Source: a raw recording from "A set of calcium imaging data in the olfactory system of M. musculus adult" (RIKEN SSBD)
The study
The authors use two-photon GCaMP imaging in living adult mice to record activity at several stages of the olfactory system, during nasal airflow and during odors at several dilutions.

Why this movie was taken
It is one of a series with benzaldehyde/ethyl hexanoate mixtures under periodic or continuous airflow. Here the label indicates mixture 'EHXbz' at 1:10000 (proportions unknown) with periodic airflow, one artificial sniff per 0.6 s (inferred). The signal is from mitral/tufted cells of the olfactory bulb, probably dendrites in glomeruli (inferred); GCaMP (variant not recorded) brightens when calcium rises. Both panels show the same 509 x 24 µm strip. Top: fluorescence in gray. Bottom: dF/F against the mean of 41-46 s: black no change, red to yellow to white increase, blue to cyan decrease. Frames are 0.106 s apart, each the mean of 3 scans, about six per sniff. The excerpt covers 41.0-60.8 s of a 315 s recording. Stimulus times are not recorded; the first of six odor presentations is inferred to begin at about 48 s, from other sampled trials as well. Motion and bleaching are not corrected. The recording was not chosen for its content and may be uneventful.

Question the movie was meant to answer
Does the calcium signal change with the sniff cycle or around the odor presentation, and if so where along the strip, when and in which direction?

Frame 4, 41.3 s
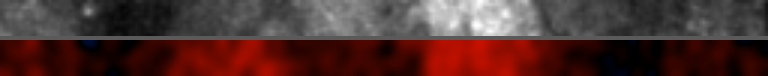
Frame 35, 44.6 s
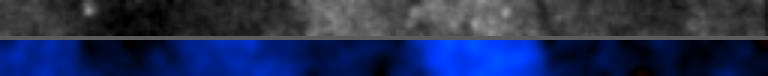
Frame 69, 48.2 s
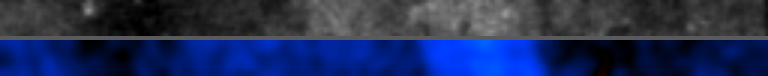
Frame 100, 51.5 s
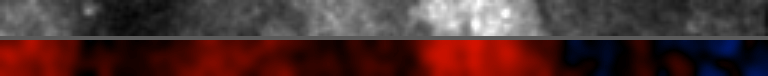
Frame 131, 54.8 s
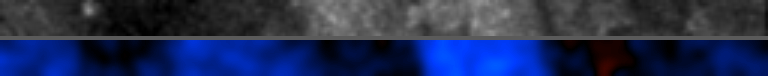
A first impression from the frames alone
Dense patch resumes airflow volleys while its adjacent glomerular tissue still has high calcium. Frames: at 50.0 s the dense patch is near its deepest (about -38%), while the far end and the neuropil between the domains are only slightly above baseline. By 50.3 s the dense patch cycles again, peaking at about +25%. At 50.5 s the tissue just past its edge is still strongly raised while the dense patch is only in an ordinary sniff phase. So the suppression neither scales with nor ends with calcium in the adjoining excited tissue. Inference: this weighs against suppression driven simply by that neighbour's ongoing activity and favours an odor-timed cause, such as silenced sensory axons or inhibition from glomeruli outside the strip. Calcium can outlast spiking, so this is not decisive. The outermost tissue clears by 50.5 s, so indicator decay alone explains the lingering signal poorly unless the two areas clear calcium at different rates.

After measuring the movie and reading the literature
Silenced smell patch restarts while neighbours stay bright
In four of four recordings, a silenced patch of mouse olfactory bulb starts to recover at the end of an odor while the excited tissue beside it is still bright, but slow sensor decay and the shared timing of the odor mean this overlap cannot show what silenced the patch.

The tests that would settle the cause, namely imaging of sensory axons or glutamate, more presentations and varied odor duration, cannot be run on these files. What follows is timing only, from one strip in four movies.

SEEN. The dense patch brightens with each artificial sniff, misses two sniffs during odor (falling to -40%), and starts to recover at 50.08 s, peaking at +24% at 50.29 s. A pre-odor fit predicts 50.26 s, so it rejoins its old 0.597 s clock. Adjoining tissue is then still +27%, 22% of its peak, and +26% at 50.50 s. The first reader's overlap is therefore real, but 'strongly raised' is generous, and the far end at 50.0 s was +48%, not nearly baseline. Part of the 50.50 s value is a small second rise in the near region.

The overlap occurs in 4 of 4 movies, at 22-23% of neighbour peak in periodic flow and 52-76% in continuous flow. Motion and duplicate frames do not explain it. Three-scan averaging and 4 µm blur could mix the boundary and soften timing by about a frame, but the six inner sub-columns agree. Clipping and an unsubtracted detector offset affect amplitude more than order. The excerpt leaves one presentation per movie.

INTERPRETED. Sensor calcium outlasts activity, so I deconvolved it. In periodic flow (2 of 2) near activity is 3-6% of peak over frames 87-89 at tau 0.2 s, and a simulation shows that a 14% tail would have been detected; there the overlap is mostly sensor decay plus sniff gating. In continuous flow this fails: in 4 of 4 releases near activity is still 20-60% of peak at the first rise. It is falling, and unmodelled rise time may smear it, but release does not wait for it to stop. The 'hot' area also keeps about 10% in the main movie. Tau is unmeasured, and larger values hide such residues.

These results neither confirm nor refute the reader's inference. Against 'neither scales with' neighbour calcium, dense and near signals are inversely related in continuous flow (raw -0.60 and -0.79), though baseline shifts nearly reach the deconvolved value in one movie. In favour of it, release precedes the end of neighbour activity there. Odor-timed loss of input and inhibition from falling neighbour activity both fit.

The nearest paper opened, PMC8059884, reports that mitral/tufted calcium suppression is nearly always accompanied by glutamate suppression, which favours lost input in general but was not tested here. The likely source paper was not accessible.

Verdict: a repeatable overlap, partly misdescribed; cause and mechanism untested.

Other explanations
1. Odor-timed loss of sensory drive (reader's favoured cause). For: airflow-locked drive vanishes for exactly two sniffs, returns on the old clock, and follows each odor pulse; release can begin while neighbour activity is 20-60% of peak (continuous, 4 of 4 events). Untested: no input signal. About 50%.

2. Inhibition from excited glomeruli, in or outside the strip. For: inverse timing with neighbours; release begins as their activity falls, as graded or thresholded inhibition would allow. Against: the same 4 events show release before neighbour activity ends; anything odor-driven shares this timing. The late near bump at 50.4-50.6 s does not deepen the dense trough (-19%, pre-odor mean -23%), but it is small. About 40%; not exclusive with 1.

3. True lingering firing next door that fails to inhibit the patch (reader's reading). For: residual deconvolved activity in continuous flow and in 'hot'; the late near bump (0.14 against 0.074 in the main movie; only 0.087 against 0.081 in BZehx periodic). Against: near activity is 3-6% of peak over the periodic release; the bump comes after it. About 15%.

4. Motion, focus, bleaching, light spill. Shifts at most 0.5 px, stable clock, four movies agree. Under 3%.

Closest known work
PMC8059884 (nearest; opened in passages). Same: odor-evoked suppression of mitral/tufted calcium, nearly always accompanied by glutamate suppression. Differs: simultaneous glutamate imaging, no comparison of one glomerulus's release with its neighbours' decay in the passages read. Left as new: only the sniff-timed release in this strip, in 4 movies.

PMC6597857 (opened in passages). Artificial inhalation and GCaMP; sparse inhalation-linked suppression. No offset comparison in the passages read.

PMC11908152 (opened in passages). Suppressed mitral/tufted glomeruli, suppression growing with excitation. Release time is not its test.

PMC7335155 (opened in passages). Mixture suppression and inhibitory responses in sensory neurons; input only.

PMC13116878 (opened in passages). Airflow-driven basal glomerular activity; inhibited glomeruli can show graded decreases. No sniff-resolved recovery in the passages read.

Inagaki et al. 2020 (cited) was not opened.

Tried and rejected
- 'Neighbour activity ends before release' as a general rule: holds for the near region in 2 of 2 periodic movies, fails in 4 of 4 continuous-flow releases. Withdrawn.
- Dense-neighbour correlation as evidence for neighbour-driven suppression: not decisive, because raw calcium does as well in one continuous movie, baseline shifts nearly match it in another, and odor timing is shared.
- Release lag in periodic flow: recovery is visible only at a sniff.
- Single-exponential decay fits: main-movie near (0.72 s) and left (0.96 s) are distorted by resumed activity; a range of tau was used.
- Gray-panel dF/F: larger values (near +62% at 50.08 s), presumably from display black level; colour values quoted.
- Spatial gradient of release inside the patch: none seen.

